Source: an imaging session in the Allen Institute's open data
# Cells that fire between the pictures, in a mouse that often ran too fast to answer in time

A few excitatory neurons in this mouse's visual cortex were most active when there was nothing to see. As pictures flashed on and off, they climbed through each grey pause and were cut off by the next picture. If a picture failed to come, most kept climbing. They looked like cells that expect something. Yet in the largest group the climb almost vanished when the mouse stopped running, although the pictures kept the same beat.

Running shaped the whole session. For the first 13.5 minutes of the task the mouse mostly sat and licked impulsively. Then, within seconds, she took up a cycle of sprinting, braking and licking, and kept to it for the rest of the hour. Her earnings rose fivefold, but her speed also made her late for changes that she had evidently seen. Meanwhile, just under the cortical surface, a few other neurons each answered a single picture with almost no failures.

## The circuit and the task

Primary visual cortex (V1) is the main cortical recipient of signals from the eye. The lateromedial area (LM) lies beside it and is one of its chief targets. In both, excitatory neurons carry the picture onward, while inhibitory neurons regulate when and how strongly they fire.

Excitatory cells of one five-month-old female were imaged about 11 times a second with the calcium indicator GCaMP6f, whose brightness follows firing. There were 334 active cells in four fields: 161 in V1 at 275 µm depth, 31 in V1 at 371 µm, 93 in LM at 275 µm and 49 in LM at 67 µm. The 275 µm fields lie roughly where layer 3 meets layer 4. The 67 µm field skims the uppermost cell bodies. The neuropil, the mesh of fibres between cells, brightened about 50 ms after each picture appeared.

One of eight natural pictures flashed for a quarter of a second every 0.75 s, repeating until it changed to another. A lick within about 0.75 s of a change earned water, and a premature lick postponed the change. Occasionally a flash was omitted. The mouse had trained on different pictures, and this was her third session with these. Grey screen preceded and followed the hour of work, and a short film ended the session.

In all, 148 cells (44%) responded clearly and preferred some pictures to others. These picture cells made up 58% of the V1 field at 275 µm and 27% of LM at the same depth. During the running phase, the population's response to a single flash identified the picture 99% of the time on held-out trials.

## 1. A small group of LM cells fills the gaps

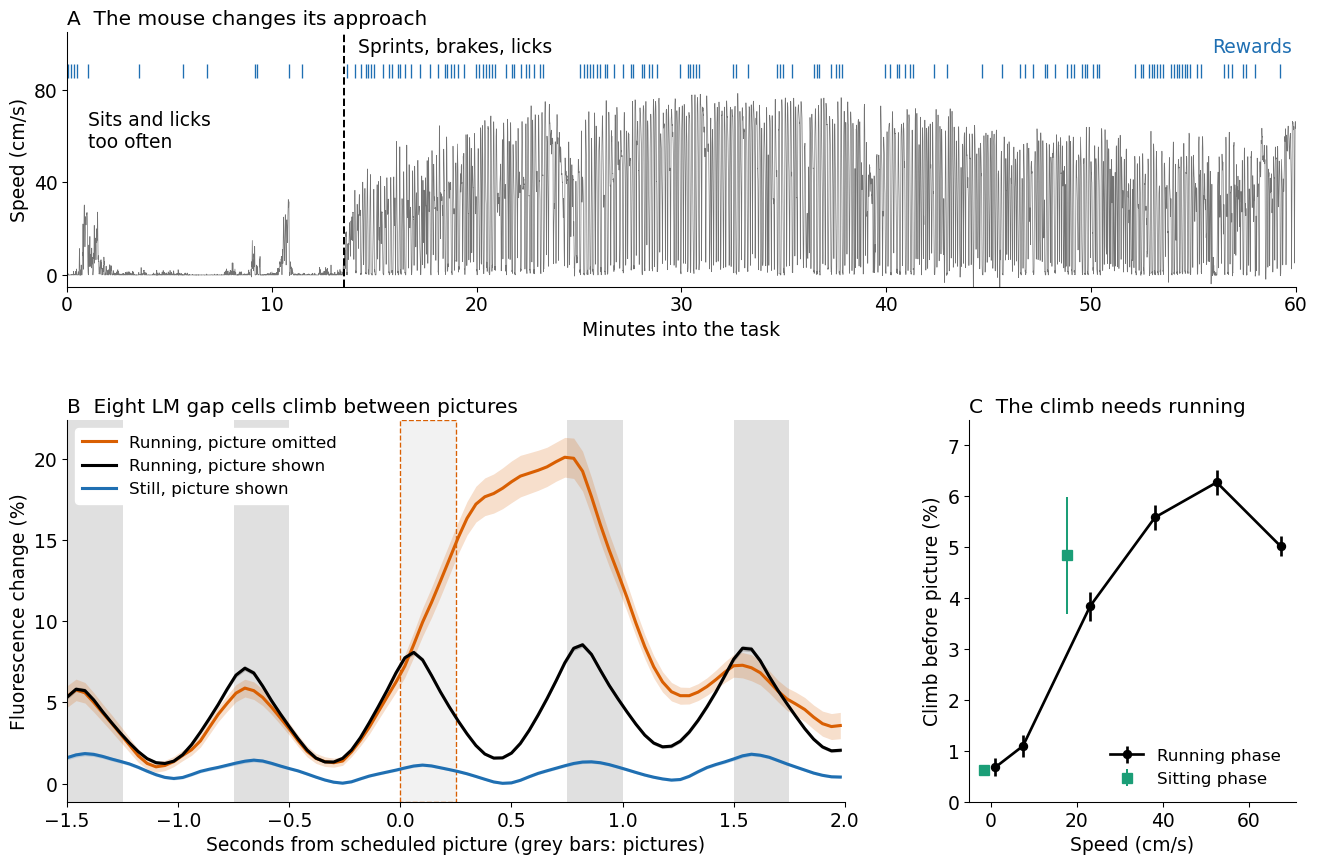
Fourteen cells brightened consistently in the last 0.3 s before a picture appeared. Eight of these gap cells lay in LM at 275 µm, where they were 9% of the population, against 1% in V1 at the same depth (p = 0.006). A looser definition gave 17% and 7%. They were not peculiar to LM, since deeper V1 held two among its 31 cells. The climb belonged to the cells themselves: it was visible in their raw fluorescence, and all twelve cells picked from half of the session climbed in the other half too.

The eight LM cells began to rise about 0.2 s after a picture disappeared and turned downward within about 0.1 s of the next one's arrival (panel B). The group climbed after every one of the eight pictures. Its members did not cluster significantly, and their fluctuations from flash to flash were nearly independent, with a mean correlation of 0.04.

When a picture was omitted during running, the climb simply continued through the moment it was due. Fluorescence reached 19% above baseline, compared with an ordinary peak of 8%. Six of the eight cells overshot in this way, although one supplied about two-fifths of the total. These cells need not have detected the omission to produce a large response to it. The picture that normally stops them just never came.

Electrical recordings in the same task likewise found that cortical firing ramps through omissions without a break (Science Advances, 2025, PMC12094227). Similar ramps occur in untrained mice (Science Advances, 2026, PMC13496207). The probable mechanism is that any picture recruits broad inhibition, and that gap cells recover as it wears off.

## 2. In these cells the climb goes with running

The two phases of behaviour were very different (panel A above). In the sitting phase the mouse began a bout of licking about every 2.4 s, spoiled 284 of 296 trials and earned 0.5 rewards a minute, besides five free ones. In the running phase she was moving 80% of the time, licked about every 7.2 s and earned 2.8 rewards a minute. Her pupil was a quarter wider.

The eight LM gap cells followed her legs more closely than her success. Their climb before each picture was 5.5% while she ran and 0.7% during her brief stops, rewarded or not, and all eight showed the difference. In the sitting phase it was 0.6%, except during a few short runs, when it reached 4.8% (panel C). At matched pupil size the contrast remained, at 5 to 6% against 0.3%. Allowing for sideways brain movement, gaze and time in the session did not reduce it.

Running raised their activity even without pictures. On the steady grey screen before the task, their fluorescence stood 7.7% above baseline during running and 0.7% at rest, with two cells supplying most of the difference. After the task the contrast was weaker, 3.4% against 1.4%.

Some of their behaviour did resemble expectation. The climb grew from 3.6% just after a lick to 6.4% four to seven seconds later, when a change was more likely. But speed and acceleration followed the same cycle. With movement and the other measured conditions accounted for, the growth shrank to 0.4 ± 0.6 percentage points (mean and standard error). Gap cells were slightly more active before premature licks, yet they added nothing to a prediction of those licks based on the mouse's movement and waiting time.

The simplest account is a running-related drive that each picture interrupts, although the unvarying beat leaves room for learned timing. A rebound probably adds to it, since omissions raised these cells well above their level on steady grey. The rule was not universal: both gap cells in superficial LM and one in deeper V1 climbed more when the mouse was still.

Other work offers a candidate source. VIP interneurons, which release excitatory cells by inhibiting other interneurons, are active during running and prefer low contrast (eLife, 2020, PMC7591255). They also ramp through omissions of familiar pictures (eLife, 2020, PMC7043888). That they open the gate for these LM cells is a guess, since no inhibitory cells were recorded.

## 3. The cortex registered changes that the mouse was too fast to collect

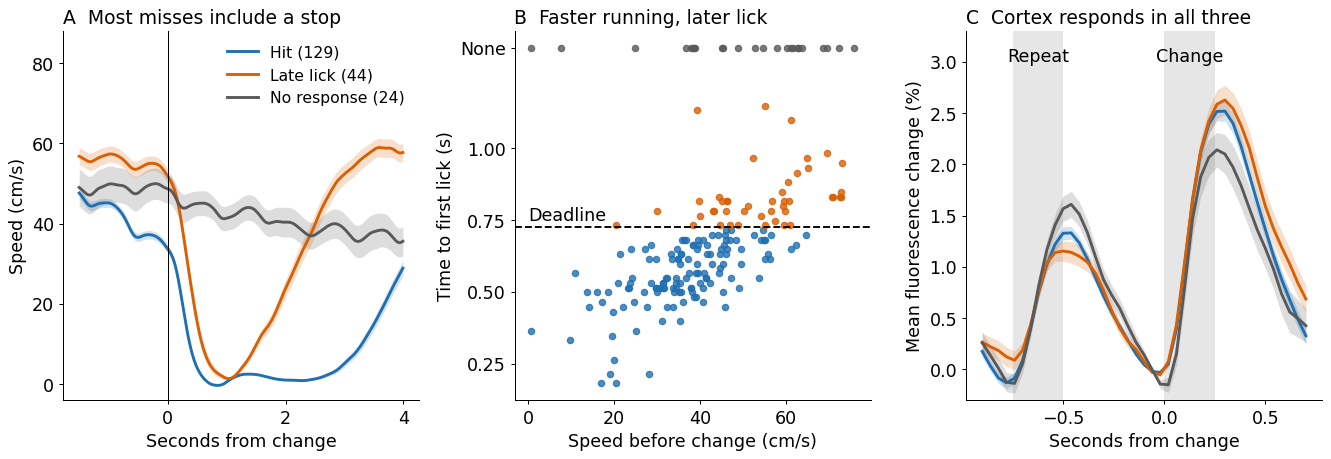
In the running phase the mouse collected 129 of 197 changes and officially missed 68. On 44 of those misses, however, she braked hard and licked just after the deadline, within 1.15 s of the change. Only 24 changes drew no prompt response.

Every additional 10 cm/s of speed delayed her lick by about 80 ms (rank correlation 0.74). Below 45 cm/s she collected 84% of changes, and above 60 cm/s only 11%. The late licks were not random guesses. Above 45 cm/s, a lick followed within 1.25 s of 81% of changes but only 8% of comparable unchanged flashes.

The cortex treated late trials like hits. The early population response differed by 2 ± 7% once picture, speed and time were accounted for. Activity in the first quarter second marked the flash as a change on 80% of hits and 93% of late trials, against 18% of the repeats that preceded changes.

It also marked most of the 24 changes that the mouse ignored, between 17 and 22 depending on the measure of activity. The signal may have been weaker on those trials. Fluorescence showed no clear deficit after the same adjustment (4 ± 9%), but firing inferred from the larger calcium transients was 22 ± 10% lower.

Most of this animal's misses therefore arose after the visual cortex had done its part. The likely bottleneck is mechanical. She began braking about 0.2 s after the change on hits and late trials alike, and slowed almost to a halt before licking. Her hit rate alone would badly understate what she saw.

## 4. Superficial LM holds cells devoted to one picture

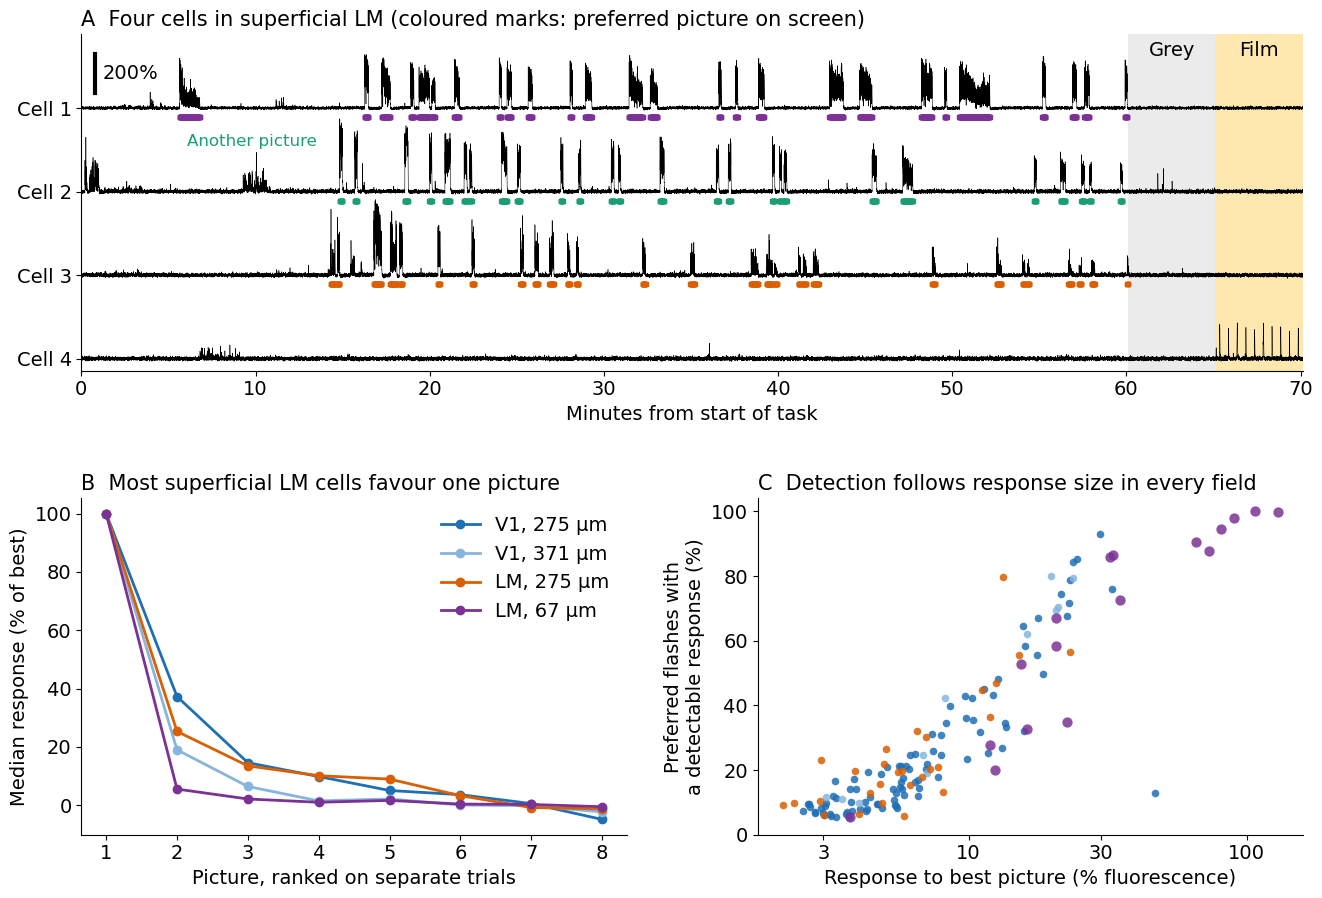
The 17 picture cells at 67 µm in LM were, as a group, the most selective in the recording. For the median cell during the running phase, the second-best picture evoked about 5% of the response to the best. The corresponding figure was 25% deeper in LM, 37% in V1 at 275 µm and 19% in V1 at 371 µm (panel B). Their responses were also about five times larger, and were detectable on a median 70% of preferred flashes, against about 20% in the other fields together.

Cell 1 in the figure answered 836 of 841 flashes of its picture and only 14 of the 3,806 flashes of other pictures. Cell 2 answered all 384 flashes of its own, though it also answered another picture during the sitting phase. Samples of 31 superficial LM cells identified the picture on 79% of flashes, whereas equal samples at 275 µm managed 60% in V1 and 43% in LM.

Most of these cells did little during the film. Only 3 of the 17 followed it reliably, against 46 of the 93 picture cells in V1 at 275 µm. The field had not gone out of focus, since about a dozen of its other cells followed the film. Cell 4, nearly silent through most of the task, fired at one moment in each of the ten showings.

Such behaviour suggests a high threshold, with a cell staying silent until a particular combination of inputs arrives and then firing a burst. In V1, superficial cells are known to be less often responsive and more sharply tuned to orientation than deeper ones (eNeuro, 2020, PMC7092962). Here, though, depth cannot be separated from response size. Deeper cells with equally large responses were just as dependable (panel C) and nearly as selective. Shallow cells are also imaged more cleanly, and many cell bodies in this field were never active enough to be counted.

Preferences formed no evident map. Two superficial cells devoted to the same picture lay 274 µm apart. In V1 at 275 µm, the similarity of picture preferences averaged 0.04 for cells 20 to 50 µm apart and zero at 100 to 200 µm, with no significant trend.

## 5. Adaptation marks a change, and an omission can counterfeit one

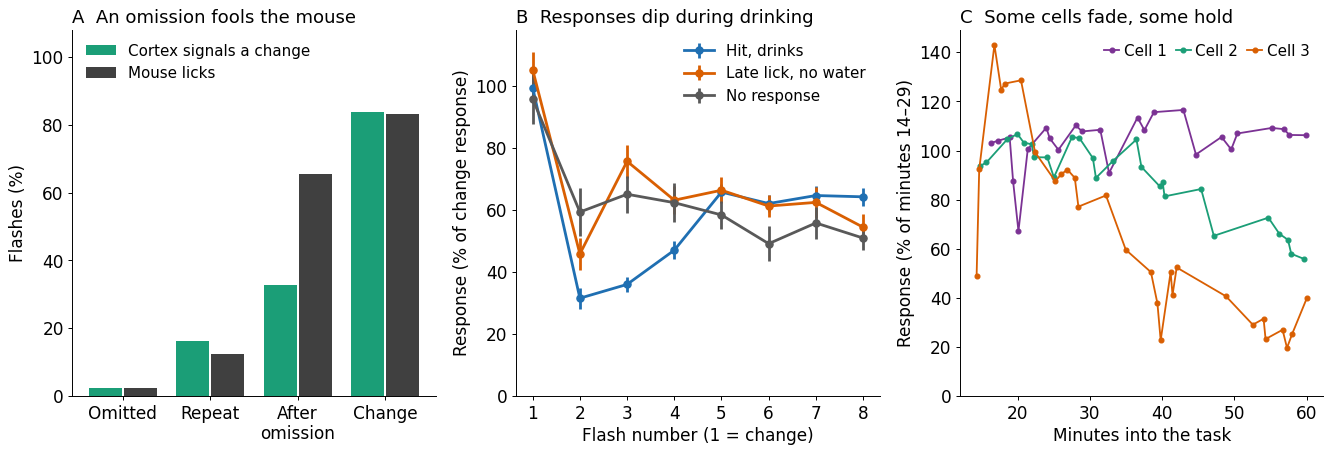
Most picture cells responded best to the first flash of their picture. By the sixth to eleventh flashes, the median rise in fluorescence had fallen to 71% of the first in V1 at 275 µm, 61% in deeper V1, 62% in LM at 275 µm and 51% in superficial LM. The true size of this adaptation is uncertain, because each repeat rides on the fading glow of the last. With that glow discounted, the median cell kept 84% of its response and V1 at 275 µm barely adapted, whereas inferred firing fell to about 40% overall. A slower decline followed. In 14 long sequences during running, responses after the thirtieth flash were a further 15% smaller.

A circuit that weakens with repetition holds a brief memory, because a strong response then means that something is new. A model with depressing synapses reproduces both neural responses and mouse errors in this task (PLoS Computational Biology, 2021, PMC8480767). Such a memory should be fooled by a pause that lets it recover.

This mouse behaved as if fooled (panel A). When she had not licked for at least three seconds, she licked at 40 of 61 pictures that followed an omission, or 66%, although these were never changes. Ordinary repeats drew licks 12% of the time. The empty slot itself, when the gap cells were most active, drew one lick in 43 opportunities. She was already slowing during it, however, by 12 cm/s against 7 over an ordinary repeat, so the pause may have primed her.

After an omission the population signalled a change on 33% of flashes, up from 16%. The picture cells' inferred firing rose by about a fifth, although their fluorescence response barely grew once the fading glow was discounted. Recovery from adaptation thus seems to push in the right direction, but the mouse was fooled twice as often as this sample of cortex. Her ordinary premature licks came with no extra change signal (17%), and probably reflect timing or impatience.

## 6. Picture cells quieten during drinking

After a hit, responses fell well below their adapted level and recovered about three seconds after the change (panel B above). On the third and fourth flashes, while the mouse drank, they were 40% smaller than on the same flashes after an unrewarded late lick. They were 35% smaller than after changes she ignored. Four-fifths of the picture cells responded less during drinking than later in the sequence.

Standing still explains little of this. During unrewarded stops, picture responses were about 95% of their size during running, a strikingly small difference beside the eightfold change in gap cells. The eye stayed open while she drank. Her pupil was about 10% narrower than after late licks, but speed, pupil, gaze and sideways brain movement together accounted for only a fifth of the dip.

Some of what looks like rapid adaptation in this task therefore depends on what the animal does next. A brief withdrawal of arousing input during consumption is a plausible cause. Reward and sustained licking always came together, so their effects cannot be separated here.

## 7. The picture code shifted with the change of behaviour, then drifted

The pattern of cells that stood for each picture differed between the two phases. Patterns from the running phase identified 98% of pictures shown during that phase's stops, but only 58% of those shown while the mouse sat still early on. The cells that later carried each picture responded only about half as strongly then. Her premature licks had prolonged the early sequences to as much as two and a half minutes, so adaptation contributed. Even among flashes early in a sequence, however, accuracy reached only 69%.

The early code was not just a fainter copy. Patterns from the sitting phase identified 88% of its flashes, among the six pictures shown in its few sequences. Cell 2 lost over four-fifths of its response to the picture it had answered in that phase.

Gaze explains only part of the shift. When running began, the pupil moved sideways by about a quarter of its own diameter over several minutes and largely stayed there, so each cell viewed a different part of each picture. Yet when the eye lay partway toward its early position during the running phase, accuracy held at 98%, against 60% for similar gaze while she sat. Only the farthest excursions lowered it, to 76%. Arousal is a likely further cause, since accuracy reached 97% in the first minute of running, with the pupil wide and the eye less than halfway to its new position.

Within the running phase, the median picture cell lost 22% of its response between the first and last thirds. The loss was uneven: 23 of the 148 cells declined significantly and 7 grew. In superficial LM, Cell 3 fell to 30% of its earlier response and Cell 2 to about two-thirds, while Cell 1 held steady (panel C above). Their resting brightness changed by less than 3%, which argues against bleaching, and 22 of the 30 trends survived allowance for speed, pupil and gaze. Slow habituation of particular inputs is a reasonable guess, though the fields slid 6 to 17 µm sideways over this period and their focus may have drifted too.

The population tolerated this well. Patterns from the first third of the running phase still identified 97% of pictures in the last third. In this one mouse, half an hour of gradual change in single cells disturbed the picture code far less than the switch from sitting to running did.

